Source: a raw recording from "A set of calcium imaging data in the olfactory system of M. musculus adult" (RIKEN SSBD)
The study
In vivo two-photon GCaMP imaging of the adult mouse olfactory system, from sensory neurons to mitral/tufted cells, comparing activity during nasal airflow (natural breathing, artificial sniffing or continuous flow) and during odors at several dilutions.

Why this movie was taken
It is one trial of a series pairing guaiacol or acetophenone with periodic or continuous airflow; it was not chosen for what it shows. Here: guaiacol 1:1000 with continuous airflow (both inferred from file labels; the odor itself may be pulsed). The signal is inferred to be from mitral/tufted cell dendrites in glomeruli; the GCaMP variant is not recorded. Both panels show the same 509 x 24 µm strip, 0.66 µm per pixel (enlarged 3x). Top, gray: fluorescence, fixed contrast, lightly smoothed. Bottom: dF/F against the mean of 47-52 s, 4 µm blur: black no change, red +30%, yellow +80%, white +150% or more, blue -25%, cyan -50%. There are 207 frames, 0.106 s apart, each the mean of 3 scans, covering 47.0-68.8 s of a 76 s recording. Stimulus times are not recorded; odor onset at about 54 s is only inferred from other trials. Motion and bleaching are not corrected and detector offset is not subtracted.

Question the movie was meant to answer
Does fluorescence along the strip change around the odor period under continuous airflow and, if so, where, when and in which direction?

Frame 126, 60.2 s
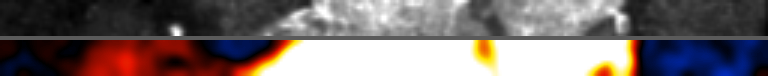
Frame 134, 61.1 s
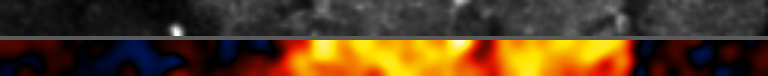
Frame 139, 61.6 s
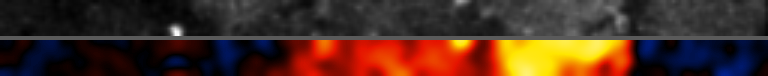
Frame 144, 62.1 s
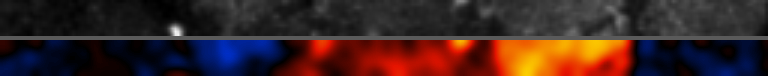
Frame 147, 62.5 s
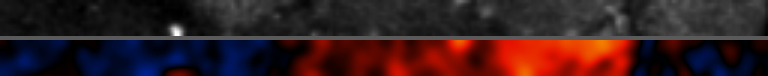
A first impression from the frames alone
Far-patch suppression does not return when its neighbour rebounds. Seen: the far patch is low from 54.8 to 60.5 s but at its mean by 60.7 s, while both strong glomeruli are still well raised. It stays near its mean at 61.3 s, when the adjacent first responder is back at about 125%, and is only about 4% low at 61.6 s. Inference: if the dip is inhibition, activity of the nearest glomerulus alone does not set it. It may follow the middle glomerulus, need a higher threshold or several active glomeruli, or come from odor acting on the far patch's own sensory input. The notes treat the recovery as release from lateral inhibition but do not use the rebound as a natural test of its source.

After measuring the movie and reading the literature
Suppressed glomerulus ignores its neighbour's after-odor rebound
In 2 of 2 guaiacol trials, a mouse olfactory glomerulus that dimmed during odor pulses showed no detectable second dimming when its neighbour briefly re-fired afterwards, but that re-firing was only about 40% as strong as a pulse response, and a dip in proportion would be missed more than half the time in a single trial.

The deciding tests (stimulating one glomerulus, imaging sensory terminals, averaging many repeats) cannot be run here, and only two trials contain the event. A proportional dip of 5% would be caught with a probability of just 0.40-0.45 per trial.

What is seen is solid. Two glomeruli respond strongly to guaiacol while a patch beside the first responder dims by about 15%. It is half recovered at 60.67 s, with its neighbour still at 347%. The neighbour falls, then rebounds to 342% at 61.31 s; the far patch averages -2.0%, whatever inner ROI is used, or -3 to -5% in the frames after the peak. In movie 13 the rebound recurs and the far patch reads +8.2%. So there is no detectable second dimming in 2 of 2 guaiacol trials, and the rebound is absent in 4 of 4 acetophenone trials. Motion, repeated frames, three-scan averaging and the color display do not explain this; scattered light or shared brightening could mask a small dip, though removing the shared part leaves none.

The first reader inferred that the nearest glomerulus alone does not set the dimming. The rebound by itself supports this weakly: it excludes an effect as large as in the train, and the two-trial mean (+3.1 against a predicted -5.0, SD 2.8) argues against a proportional one, but a supralinear law predicts almost nothing and fits equally well.

The other odor helps. At a matched neighbour level under acetophenone the patch sits at -26% in 2 of 2 continuous-flow trials. Since history differs there, I fitted filters with lag and decay. The acetophenone filter predicts -26 to -27% at the guaiacol rebounds; the guaiacol filter predicts -6% in acetophenone trains where -28 to -29% is seen. The middle glomerulus does no better. One fixed rule from either neighbour therefore fails across odors, among those tested.

Results against my reading: within acetophenone alone the first responder predicts the patch well (R2 0.91), and within guaiacol the dip follows each pulse, so neighbour inhibition that differs by odor, or that is joined by another influence, remains possible. The cause is untested. I favor reduced drive to the patch itself or pooled inhibition, together about 60%.

This is expected from print. The nearest paper opened, PMC8059884, finds that mitral/tufted suppression often goes with reduced glutamate input; PMC6367436 finds strong inhibitory sources few and scattered. What is left as new is the use of a natural rebound as a test, in one strip and two trials. The likely source paper could not be read.

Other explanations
1. Neighbour inhibition with a threshold or supralinear law, 25%. For: squared models fit guaiacol as well as linear ones and predict only -0.5 to -2.3 at the rebound. Against: the acetophenone fit is saturating, the opposite shape, and transfers badly.
2. Linear neighbour inhibition, dip hidden in noise or in shared brightening, 12%. For: main-movie shortfall under 1 SD; single-trial power 0.40-0.45; movie 13 brightens over distant regions at train end (edge and left +24); far and left patches share quiet fluctuations (r 0.28-0.57). Against: after regressing out the edge and left regions the rebound values are +1.3 and +4.6 (edge only: -1.4 and +5.9), still no dip.
3. Middle glomerulus as sole source, about 10%, inside the best class. For: already low at the rebound; a squared model predicts 0 there. Against: the guaiacol filter predicts 0 for acetophenone, observed -28 and -29.
4. Motion, scattered light, averaging or display, under 5%. Each frame averages 3 scans (0.106 s), which could blur a dip shorter than about 0.1 s but not one as long as the rebound (about 0.5 s); smoothing and fixed contrast do not act selectively in time; the clipped color panel was not used. The 47.0-68.8 s excerpt contains the whole event. Scattered light from the neighbour could fill in a small dip, but the inner ROIs agree.

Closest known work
Nearest, PMC8059884 (opened): overtly suppressive mitral/tufted calcium responses were sparse and often accompanied by reduced glutamate input; no evidence for widespread inhibition around excited glomeruli. Same: suppression is not a simple neighbour effect, and lowered excitatory drive is a named cause. Differs: no offset rebound used as a test. It also says its data fit selective interglomerular inhibition in a small fraction of glomeruli.
PMC6367436 (opened): optogenetics; strong lateral inhibition comes from about 5% of surrounding glomeruli, spread randomly. Same: adjacency does not predict inhibition. Differs: light-evoked spikes.
PMC4801895 (opened): surround inhibition seen below spike threshold, fast and phasic, up to 500 µm, falling with distance. Differs: membrane potential; partly favors neighbour inhibition.
PMC11908152 (opened): mitral/tufted glomeruli; more excitation goes with more suppression; normalization model. Differs: concentration series.
PMC7335155 (opened): antagonism and some inhibitory responses in sensory neurons. Differs: sensory neurons, mixtures.
PMC3578271 (not opened; abstract only): juxtaglomerular cells code odor offset.
Left as new: only the single-strip, two-trial use of a natural rebound as a test.

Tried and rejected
Single-odor filter fits as a way to name the source: too similar to decide. Step-plus-source fit: unstable in the main movie, not used. Periodic-flow acetophenone: no filter fits well (R2 0.36-0.38) or predicts its deep dip after the train (-30, -35). Late rise of the first responder as a second test: far patch -4.5 and +21.6 at the peaks, inconsistent. The left patch's low values at the main-movie rebound (about -19 for three frames) first looked like a re-dip, but its 6-frame mean (-9.1) equals its level at 62.5-64 s (-8.4), and movie 13 shows +8.8. Movie 13's positive far values not taken as disinhibition, since distant regions brighten too. The regression analysis first failed on a syntax error and was rerun.

